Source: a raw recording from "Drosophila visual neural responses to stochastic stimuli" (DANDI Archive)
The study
The authors alter ion channel expression in single cell types of the fly's motion-detection circuit and ask how the timing of excitatory and inhibitory inputs relates to the speed tuning of motion detection. The direction-selective T4 cells (light edges) receive excitation from Mi1 and Tm3 and inhibition from Mi4 and CT1.

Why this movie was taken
It is one of many recordings of Tm3 voltage signals, from control flies and flies with RNAi against the slowpoke potassium channel or the cacophony calcium channel in Tm3. This is a control (Tm3_ArcLD), a living female Drosophila melanogaster, optic lobe, two-photon at 930 nm. One greyscale panel shows ArcLight in Tm3, which dims slightly on depolarisation; changes may be too small to see. Visual stimuli were used in the session, but what was shown during this clip and when is not stored. Stripes or uniform flicker are probably stray stimulus light. The clip is an excerpt (raw frames 946-1725 of 10060), 4 averaged per frame, 195 frames over 59.69 s assuming 13 Hz (the series header says 3 Hz, taken to be an error). Frames appear already motion-corrected, which can leave black margins and jumps; 1 px smoothing, fixed contrast, gamma 0.8, enlarged 2x. No bleaching correction. Scale not recorded; orientation arbitrary. Not chosen for its content; it may be uneventful.

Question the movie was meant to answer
How does the membrane voltage of Tm3 neurons in an unmanipulated fly vary over time during a visual stimulus session?

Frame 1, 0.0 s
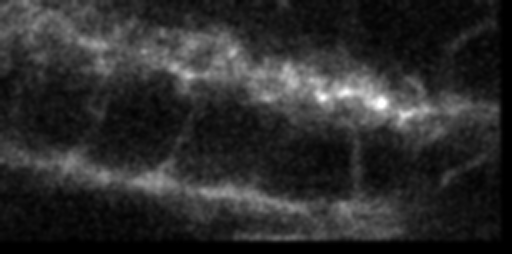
Tm3 neurons are columnar cells of the fly's medulla, repeated across the retinotopic map. From other work, their membrane potential follows luminance and they are cholinergic inputs to T4 (PMC8891015). L1, their main input, hyperpolarises when light increases and releases less glutamate; inhibition through both the glutamate receptor GluClα and the GABA receptor Rdl turns this into a Tm3 depolarisation, and the inversion is distributed rather than resting on the L1 synapse alone (PMC6845231). Tm3 excites T4 dendrites in layer M10, supplying part of the drive whose timing against Mi4 and CT1 inhibition shapes speed tuning. Voltage-gated calcium channels such as cacophony and calcium-activated potassium channels such as slowpoke could set how fast that signal rises and decays; this control fly keeps both, giving the baseline.

Here the Tm3 population forms two arbor layers, a thick, uneven band and a thinner one, joined by a few fine neurites crossing a nearly unlabelled gap. These are probably two medulla strata, perhaps the distal arbors and the M9/M10 terminals, but the frame does not settle which is which. Most connecting neurites probably lie outside the optical plane.

ArcLight sits in the membrane and dims as the cell depolarises, but its brightness also follows membrane density and expression. The brightest clumps in the thick band are therefore probably dense or strongly expressing arbors, not hyperpolarised cells. One frame cannot give Tm3's voltage; only changes within the same arbor over time can.

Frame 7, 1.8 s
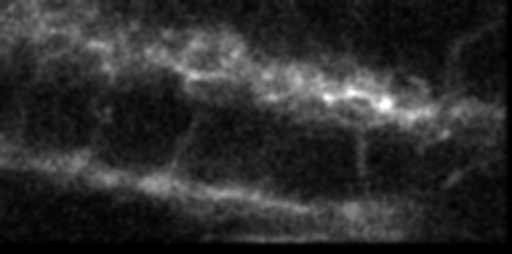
No Tm3 voltage change stands out over these 1.8 s. Both arbor layers keep their overall brightness to within about 3%, with no sustained dimming that would suggest the population depolarising together. This doesn't mean the cells are silent: from other work, Tm3 responds to light steps with graded signals, and ArcLight dims by only a few percent. Each frame here averages about 0.3 s, so a brief response would be mostly smoothed away.

What does change is how the living brain sits in the optical plane. The neurite crossing the gap below the brightest arbors nearly vanishes at 1.5 s, as those arbors blur, then both sharpen by 1.8 s, although the neurite's far end is now lost. Depolarisation should not dim a neurite that strongly or blur its neighbours, so small tissue movements, probably from muscle or gut activity, are the likelier cause. Fine neurites are therefore poor voltage readouts here; averages over the broad arbor layers are safer.

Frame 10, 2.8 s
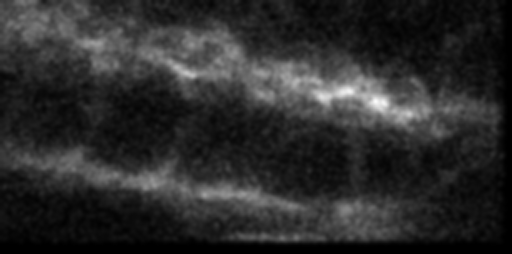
The Tm3 arbors of both layers dim together by about 5% at 2.2 and 2.5 s, while the tissue is still sharp, and are back to their earlier brightness by 2.8 s. A brief shared depolarisation would look like this, because graded voltage spreads through both strata and ArcLight dims by only a few percent. A small change in depth could do the same, and two frames cannot decide.

The brain probably moved again. At 2.2 and 2.5 s, the neurite below the brightest arbors can be followed almost to the thin layer, including the far end lost at 1.8 s. By 2.8 s, it and its neighbours across the gap widen and fade together while the bright arbors smear. Fading with blur in several columns at once fits tissue slipping out of focus or moving during the averaged frames, better than depolarisation. Two such episodes are too few to call it rhythmic.

The sharper moments also suggest that the two layers are arbors of the same cells. Graded voltage would then spread along these thin neurites from one stratum to the other, so Tm3's membrane properties could shape the signal before it reaches its output synapses.

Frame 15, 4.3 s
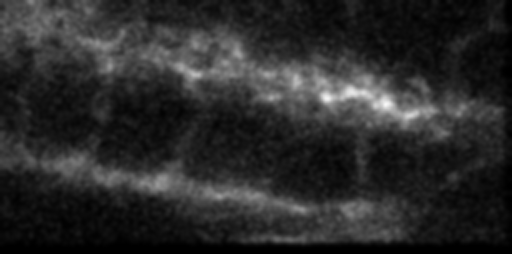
The Tm3 arbors in both layers are about 5% dimmer at 4.3 s than at 4.0 s, and the drop is shared rather than confined to the brightest arbors. A similar shared dip at 3.4 s lasted a single frame. ArcLight would dim in this direction and by about this much if the whole population depolarised, but the neurites in the gap also change shape, so a shift of the tissue plane could contribute.

The tissue came back into focus at 3.1 to 3.4 s, so the fading at 2.8 s was reversible, as expected for motion. At 3.4 s three neurites can be followed across much of the gap at once, strengthening the case that both layers belong to the same Tm3 cells. The distance from the neurite below the brightest arbors to the middle one is about twice that from the middle to the farthest. This would fit regularly repeating columns with one in between lying mostly outside the plane. The neurites soften again at 3.7 s and partly recover, so the brain probably keeps making small, irregular movements on top of any few-percent ArcLight response.

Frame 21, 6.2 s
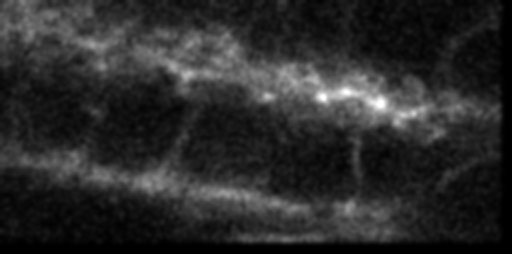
The Tm3 arbors stay dimmer through these two seconds: both layers average about 4% below their level over the first 4 s, too small a loss to see by eye but shared by thick and thin layers alike. ArcLight dims as the membrane depolarises, so this could be a sustained depolarisation of the population, carried from one stratum to the other. A slow drift in depth is the main alternative; the bright arbors are still compact in most of these frames, which argues against simple defocus.

The connecting neurites do not come and go together this time. The one below the brightest arbors thins at 5.2 s, broadens at 5.5 s, and by 6.2 s runs sharply to the thin layer. The middle neurite also becomes clear from 5.5 s, while the one farthest from the bright arbors, traceable around 4.9 to 5.2 s, is reduced to fragments. The brain is probably tilting or shifting slightly, so the plane cuts different columns. Comparing voltage between columns would therefore require tracking each arbor, since movement alone can make neighbours seem to differ.

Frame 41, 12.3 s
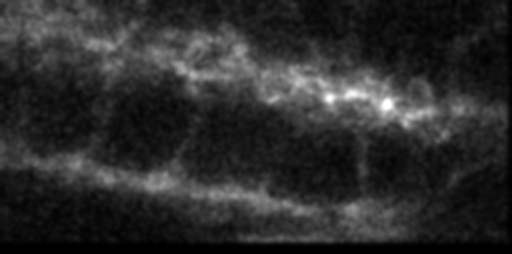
The Tm3 arbors remain about 3% dimmer until roughly 9.5 s and then brighten again, both layers together, to near their starting level by 9.8 to 12.3 s. The whole episode, beginning at 4.3 s, lasts about 5 s. If it is voltage, the population depolarised for several seconds and then repolarised, as it might during a long bright phase of a stimulus; stimulus times are not stored, so that is a guess. The return to the first level shows that bleaching did not cause the loss.

Tissue movement still accounts for what the eye sees. At 9.2 s the bright arbors smear and the two neurites farther from them almost disappear, then all partly recover by 11.4 s. The farthest neurite, only fragments at 6.2 s, reaches the thin layer at 7.1 s, further supporting the idea that both layers belong to the same Tm3 cells.

Beside the brightest arbors, a small hollow ring is clear at 7.1 and 12.3 s but indistinct at 9.2 s. ArcLight in the membrane would outline a process or swelling this way, though arbors wrapped around unlabelled tissue would look similar. Its changing clarity probably reflects focus, not voltage.

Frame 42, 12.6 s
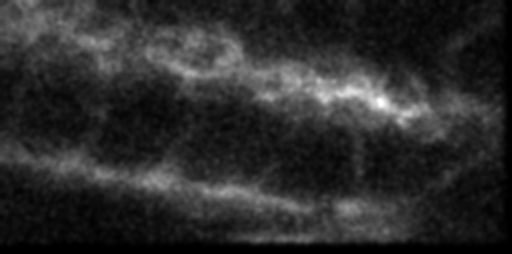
Tm3 arbors shift within the optical plane here; no voltage change can be separated from that. Of the two brightest spots in the thick layer, one nearly merges into its surroundings while its neighbour stays bright but less compact, and the neurite below them fades. A loss this large and uneven within 0.3 s exceeds the few-percent dimming expected from ArcLight. The thin layer stays about as bright, so there is no sign of a depolarisation spreading through both strata.

The small ring beside the bright arbors breaks into a partial outline, while farther along the same layer a larger oval outline becomes more complete. Some structures sharpen as others blur, which fits a slight tilt or depth change that brings different arbors into the plane. The larger oval is probably Tm3 branches surrounding unlabelled tissue, such as other neurons' processes, glia or a trachea; this favours the wrapping explanation for the small ring too, without settling it.

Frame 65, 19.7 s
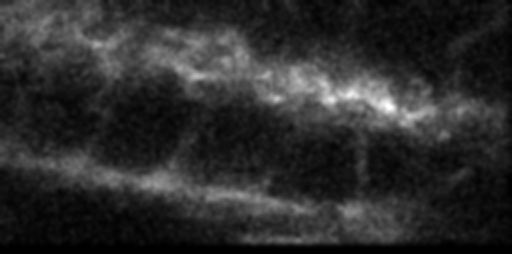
The Tm3 arbors dim slightly again from about 14 s, by about 1% in the thick layer and 2% in the thin one, and return to the higher level at 19.7 s. The change is smaller than the dimming at 4.3 to 9.5 s but has a similar length and starts about 10 s after it. Two such swings hint at a slow alternation in Tm3 voltage, perhaps driven by the stimulus, though they are within reach of slow movement.

The arbor spot that merged into its surroundings at 12.6 s is distinct again by 13.8 s and stays recognisable through 18.5 s, before the bright arbors smear once more at 19.7 s. Its recovery alongside sharper neighbours supports movement over depolarisation for that faster change.

The neurite below the brightest arbors remains visible at each sampled moment, while the middle one weakens at 16.0 s and returns by 17.2 s. The larger oval looks filled with fine, meshed arbor signal at 16.0 s and irregular at 19.7 s, but its outline and darker centre persist when these seconds are averaged. It is therefore a stable feature whose visibility depends on depth, either a gap in the arbor mesh or branches around unlabelled tissue.

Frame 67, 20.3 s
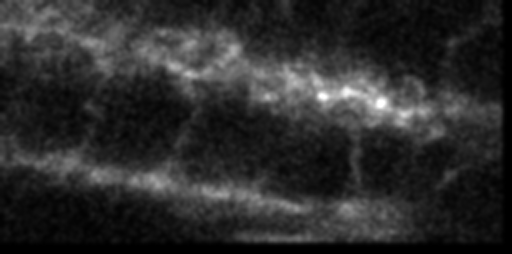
Tm3 arbors return to sharp focus over these 0.6 s, with no voltage change that can be separated from that. The smeared patches in the thick layer tighten into compact, brighter spots by 20.0 s and stay so at 20.3 s. Hyperpolarisation would brighten ArcLight, but it would not make the spots smaller or narrow the neurite below them, which goes from a wide, faint band to a thin, slightly wavy process. The thin layer keeps about the same brightness, so nothing suggests a signal shared by both strata. The tight spots are probably varicosities or branch points where membrane is densely packed.

All three connecting neurites can be followed across much of the gap at 20.3 s, the farthest as an irregular, broken line. The small ring and the larger oval outline also return, again fitting stable gaps or wrapped structures that are seen only at some depths.

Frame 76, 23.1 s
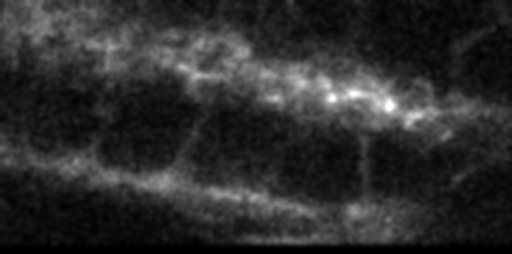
Tm3 membrane voltage still shows no lasting shift: both arbor layers are about as bright at 23.1 s as at 20.3 s. In between, the tissue slips out of focus and back at least twice. The arbor spots smear and the neurite below them fades at 21.5 s and again at 22.8 s, with sharp recoveries at 22.2 and 23.1 s. The repetition hints at recurrent movement, perhaps muscle contractions, but the timing is too sparsely sampled to establish a rhythm. The sideways step of all structures at 23.1 s, as the dark side margin disappears, is probably a change in motion correction rather than in the tissue.

The middle neurite now runs almost unbroken into the thin layer, the clearest support yet that the two strata belong to the same Tm3 cells. Beyond the brightest arbors, an oblique process is longest at 20.9 s, then shortens; it is probably another Tm3 neurite passing through the plane, though its connections are not visible.

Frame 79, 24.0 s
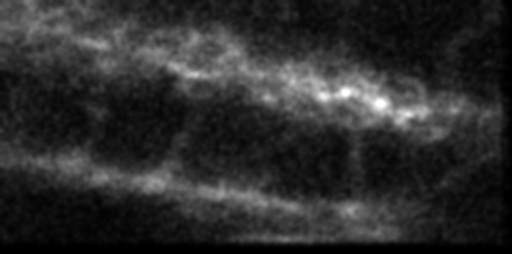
Tm3 voltage still shows no shift that can be told apart from movement: both arbor layers end about as bright as they began. The tissue slips again at 23.4 s, when the arbor spots soften and the middle neurite nearly disappears, and is back by 23.7 s. This comes only 0.6 s after the slip at 22.8 s, against 1.3 s between the previous two, which weakens the case for a steady rhythm.

At 24.0 s the arbors stay sharp while the neurite below them broadens and fades and the middle one keeps only its lower part. The small ring also becomes more complete, so the plane has probably settled at a slightly different depth. Among the brightest spots, one dims as its neighbour strengthens. Opposite voltage changes in neighbouring columns would have those signs, but the difference looks too large for ArcLight, so a changed optical section of the arbors is likelier.

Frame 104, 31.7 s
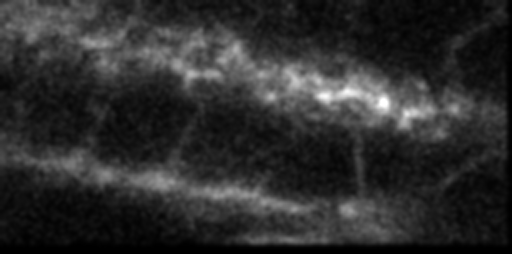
The Tm3 arbors dim abruptly in both layers between 24.3 and 24.6 s, by about 8%, while the tissue is sharp. They partly recover within a second, stay 2 to 3% below their previous level, and brighten again at about 30 s. This is the third such dimming, about 10 s after the second and again about 5 s long. A fast drop that relaxes to a smaller plateau is the form expected if the population depolarised at a light step, since ArcLight dims on depolarisation. From other work, alternating 5 s bright and dark full-field flashes are a standard test of Tm3 (PMC6845231); whether they were shown here is not stored. Slow movement or a change in excitation light is not excluded.

Movement is also present: the middle neurite nearly disappears at 27.7 s as the bright arbors soften, then both return by 30.5 s. The arbor spot that looked weak at 24.0 s is bright again by 30.5 s, so that difference between neighbours did not last.

By 31.7 s the neurite below the brightest arbors is thin and continuous almost to the thin layer, near a compact spot that is probably a terminal swelling, and the middle neurite also spans most of the gap. On the outer side of the thick layer, away from the gap, a faint process bends down toward the arbors. From other work, Tm3 cell bodies lie distal to the medulla, so this may be a cell-body fibre, which would make the thick layer the distal arbors. No cell body is visible to confirm it.

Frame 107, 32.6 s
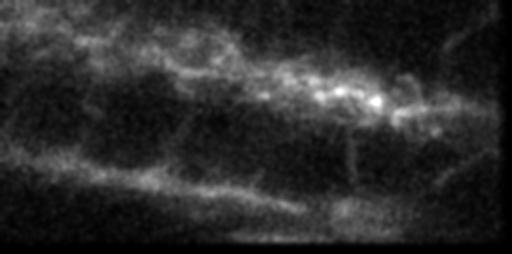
Tm3 voltage again shows no change that can be told apart from movement. The brain slips at 32.0 s, when the neurite below the brightest arbors widens and fades and the middle one nearly vanishes. The arbors are compact again by 32.6 s, but the plane has not returned to the same place: that neurite now fades short of the thin layer, the middle one stays faint, and the small ring reappears as an open arch.

The compact spot near the neurite's end spreads into a diffuse patch by 32.3 s and stays so. If it is a Tm3 terminal, depolarisation there could dim ArcLight slightly but should not redistribute it, so the plane probably now cuts a different part of the arbor. This makes a discrete terminal swelling less certain than I suggested at 31.7 s.

The outer process also loses most of its bend toward the thick layer, so its proposed role as a cell-body fibre gains no support.

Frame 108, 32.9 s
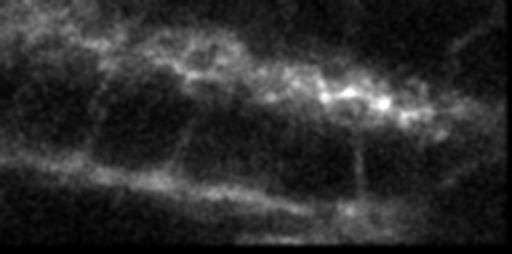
Tm3 voltage again shows no change that can be told apart from movement. The tissue plane shifts within 0.3 s, and different parts of the same arbors come into view: the neurite below the brightest arbors now runs down to the diffuse patch near the thin layer. The middle neurite and the one farthest from the bright arbors reappear as faint, broken lines across the gap. Meanwhile the small ring breaks into fragments, and the oblique process beyond the bright arbors fades. Gains and losses side by side fit a changed optical section, whereas hyperpolarisation would brighten ArcLight slightly without revealing new processes.

A compact spot is back beside the neurite's end, so I was probably too quick at 32.6 s to doubt a terminal swelling there; its return suggests a stable structure seen only at some depths, though its join to the neurite is not resolved. The larger oval also regains a dark centre, again favouring a lasting gap in the arbor mesh or unlabelled tissue.

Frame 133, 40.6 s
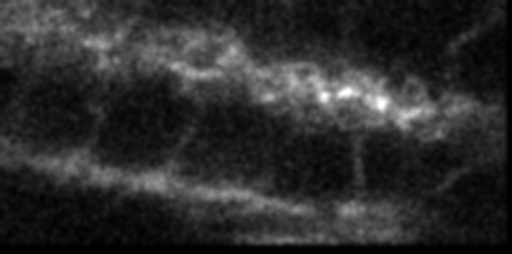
The Tm3 arbors dim for a fourth time: from about 34.5 to 37.5 s both layers are 3 to 4% below their level at 30 to 34 s, and they are bright again from about 38 s. The dimmings at 4.3, about 14, 24.6 and 34.5 s are about 10 s apart, which makes a regular alternation in Tm3 voltage, probably set by the stimulus, more likely than irregular tissue movement. The brightness at 40.6 s matches that at 32.9 s, so bleaching is not evident.

The columns also keep moving through the optical plane. At 36.9 s the middle neurite runs clearly into the thin layer while the one below the brightest arbors is short and faint. By 38.2 s the middle one is a faint, broken line and the other is clearer, and at 40.6 s both are partly visible. Such opposite changes fit a slight tilt better than voltage.

The outer process bends toward the thick layer again at 35.4 and 36.9 s, before that stretch fades. At 32.6 s I gave its lost bend too much weight: this is probably a stable fibre seen only at some depths. A cell-body fibre remains plausible, but neither a soma nor a clear join to the arbors is visible.

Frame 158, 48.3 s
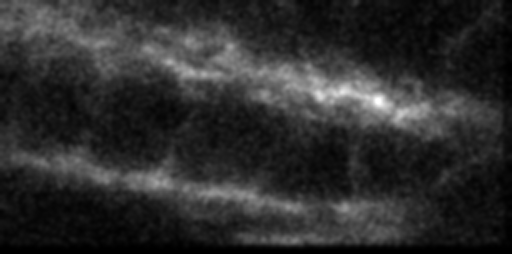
The Tm3 arbors dim a fifth time from about 44.0 s, on the same 10 s spacing, but this is the weakest episode: about 2% in the thick layer and 1% in the thin one through 48.3 s, against their level at 38 to 43.7 s. Its start coincides with the strongest blur so far, so movement could account for part of it. The weaker bright spots at 48.3 s are also better explained by movement. Arbor detail is drawn out along the thick layer, while the neurites crossing the gap widen and fade. This suggests the tissue slid along the layer while the frame was being averaged, so some fading I attributed to focus or depth may have been in-plane motion. A slip at 43.1 s had recovered by 45.8 s.

In that sharper spell, the middle neurite joins the thin layer, and the outer process regains its bend toward the thick layer, supporting a stable fibre. The oblique process also extends almost to the diffuse patch beside the thin layer. It could be a Tm3 neurite approaching its terminal at an angle, perhaps where the medulla curves, though no join is resolved.

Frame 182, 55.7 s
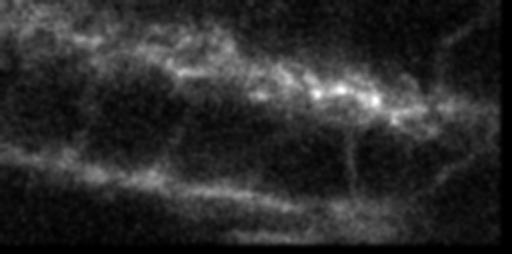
The Tm3 arbors reach their brightest level of the clip from about 51 to 54 s, 3 to 4% above the preceding seconds in both layers, then drop by about 5% at 54.8 s and stay low to 55.7 s. This sixth dimming again comes about 10 s after the last. Brightening would mean repolarisation and the drop a new depolarisation; the shared timing fits one signal reaching both strata, though a change in depth could add to it. That the arbors brighten this late also shows no net bleaching.

The slip at 48.3 s had reversed by 49.5 s, when all three connecting neurites span most of the gap. A milder slip follows at 50.8 s, then the bright arbors stay compact at each sampled moment from 52.0 s. By 55.7 s the middle neurite is reduced to fragments while the one below the bright arbors stays thin and continuous, so the plane has probably tilted slightly.

The outer process now bends down almost to the thick layer, best followed from 53.2 s, which strengthens the cell-body-fibre reading, though no soma is visible.

Beyond the thin layer, a short faint strip persists throughout. From other work, Tm3 axons leave the medulla and continue to lobula stratum Lo4 (PMC4496578), so this could be axons or another arbor sheet, but the image edge cuts it off.

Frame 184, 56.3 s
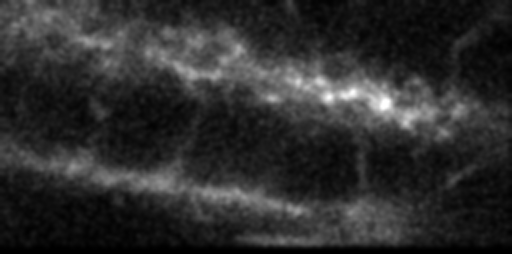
The Tm3 layers brighten by several percent from 55.7 to 56.0 s, most in the thin layer, and then hold to 56.3 s. The gain is brief and comes as different parts of the same columns enter and leave the plane, so it cannot be told apart from movement. The middle neurite, only fragments at 55.7 s, joins the thin layer at 56.0 s and spans most of the gap by 56.3 s. Meanwhile the neurite below the brightest arbors loses its upper stretch. The small ring becomes a clear arch at 56.0 s and breaks up 0.3 s later, and the oblique process reaches toward the diffuse patch before shortening again. The brightest spots stay compact throughout, so a small tilt or depth change fits better than smearing; the shared sideways step at 56.3 s is probably motion correction.

On the outer side of the thick layer, a second short process sharpens at 56.3 s, cut off by the image edge. Averages of the earlier frames show it faintly in the same place, so it is a standing structure rather than a new arrival. It could be another cell-body fibre, as expected if each columnar Tm3 cell sends one, but it does not visibly join the arbors.

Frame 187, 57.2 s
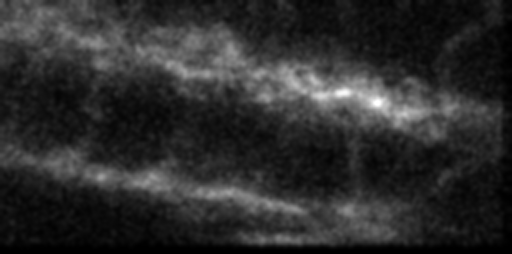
Tm3 voltage again shows no change that can be told apart from movement: the thin arbor layer keeps its brightness, and the thick one softens without a lasting loss. The tissue is still sharp at 56.6 s, slips at 56.9 s and only partly recovers by 57.2 s. During the slip the neurite below the brightest arbors appears as two faint, parallel strands, then as one again. A single neurite caught at two positions within one averaged frame would look like this, which supports the sideways motion suggested at 48.3 s, although two neighbouring neurites cannot be excluded.

At 57.2 s two bright spots are compact again, but a third is drawn into a streak and the middle neurite is nearly lost, so the plane has probably not returned to the same depth. The oblique process and outer fibre reappear faintly. The second outer process is indistinct here, but it is faint in most single frames and steady in averages, so its loss says little; another cell-body fibre remains possible.

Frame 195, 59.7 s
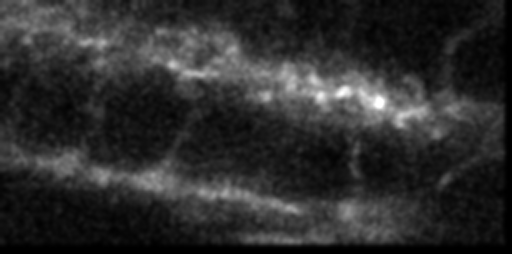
The Tm3 layers stay near the lower level reached at 54.8 s through most of these seconds, about 4% below their peak at 51 to 54 s, with the thin layer brighter again in the last frame. The streaked third spot is compact again by 57.5 s, so its change was movement, and a milder softening at 58.5 s also reverses. The neurite below the brightest arbors now appears mainly as one strand, favouring a single neurite blurred by motion at 56.9 s. By 59.7 s only its curved middle stretch is sharp, while the middle neurite joins the thin layer, so the plane has probably tilted again.

The outer process bends down to the edge of the thick layer at 57.5, 58.8 and 59.7 s. This is the best support yet for a cell-body fibre and for the thick layer being the distal arbors, though no soma is visible.

Over this minute, the eye sees no Tm3 depolarisation, yet both layers dim together six times at about 10 s intervals. Averaged over the cycle and after allowing for focus and sideways motion, the dimmer half is about 2% below the brighter half. That is the direction and size of a graded ArcLight response to a slow light alternation. The faint haze around the arbors changes by the same fraction, and stimulus times are missing, so the cause is probable rather than shown.

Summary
Tm3 neurons carry light-increment signals through the medulla. From other work, they depolarise when light rises, by a sign inversion that uses both glutamatergic and GABAergic inhibition downstream of L1 (PMC6845231), and their graded signals drive acetylcholine release onto T4 dendrites. Slowpoke and cacophony, both intact here, could shape how fast that signal rises and decays.

The movie shows two Tm3 arbor layers joined by fine neurites. The middle neurite reaches the thin layer at 23.1, 36.9 and 59.7 s, so both layers probably belong to the same cells. The outer process bending toward the thick layer, clearest at 53.2–59.7 s, favours the thick layer being the distal arbors.

Most of what the eye sees is tissue movement: arbors smear and neurites fade at 2.8, 11.7, 12.6, 21.5, 22.8, 44.0, 48.3 and 56.9 s, then recover. The brightest spots, the small ring, the larger oval and the outer processes keep the same places, so they are stable anatomy. Beneath this, both arbor layers dim together by a few percent about every 10 s, from about 4.3, 14, 24.6, 34.5, 44 and 54.8 s. There is no net bleaching; both layers end about 3–4% brighter than they began, comparing the first and last 10 s.

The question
The movie answers this in part. Tm3 ArcLight probably reports a slow, population-wide voltage alternation with a period of about 10 s. The dimmer half of the cycle is about 2% below the brighter half in both layers, after allowing for focus and sideways motion, and all six cycles go the same way. At 24.6 s the drop is abrupt, about 8%, in sharp tissue, and relaxes to a smaller plateau. Dimming means depolarisation, so these would be the light phases of something like alternating 5 s full-field flashes, a stimulus used on Tm3 elsewhere (PMC6845231). That is an inference: stimulus times are missing, and the haze around the arbors dims by the same fraction, as it would for out-of-focus ArcLight but also for a change in excitation light. Slow depth changes also remain possible. Three RNAi flies from the dataset show a similar cycle, while two other controls do not, although a cycle of this size would have been detected in them. Faster or local responses cannot be separated from movement with 0.3 s averaging.

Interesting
1. The dimming cycle is shared by both strata and by arbors along the whole layer, as expected if graded voltage reaches the terminals and the stimulus covers many columns. My confidence is high that the cycle is there and moderate that it is voltage. Aligning the traces to stimulus times, with a voltage-insensitive membrane marker in Tm3, would decide. If it is voltage, its onset and plateau are what slowpoke and cacophony knockdown should change.

2. The outer process repeatedly bends to the thick layer's edge (35.4, 53.2, 59.7 s), and shorter ones stand beside it in averaged frames. They are probably Tm3 cell-body fibres, with moderate confidence because neither a soma nor a clear join is visible. A z-stack or single-cell labelling would test this. If confirmed, it would identify the strata and show how a fibre joins the arbors.

3. The brain slips repeatedly and recovers, often within a second, mostly along the layers. I am confident that it moves, but not that the movement is rhythmic or comes from muscle or gut. Filming the proboscis and legs during imaging would reveal the cause. Behaviour-linked movement could also coincide with real changes in visual activity.

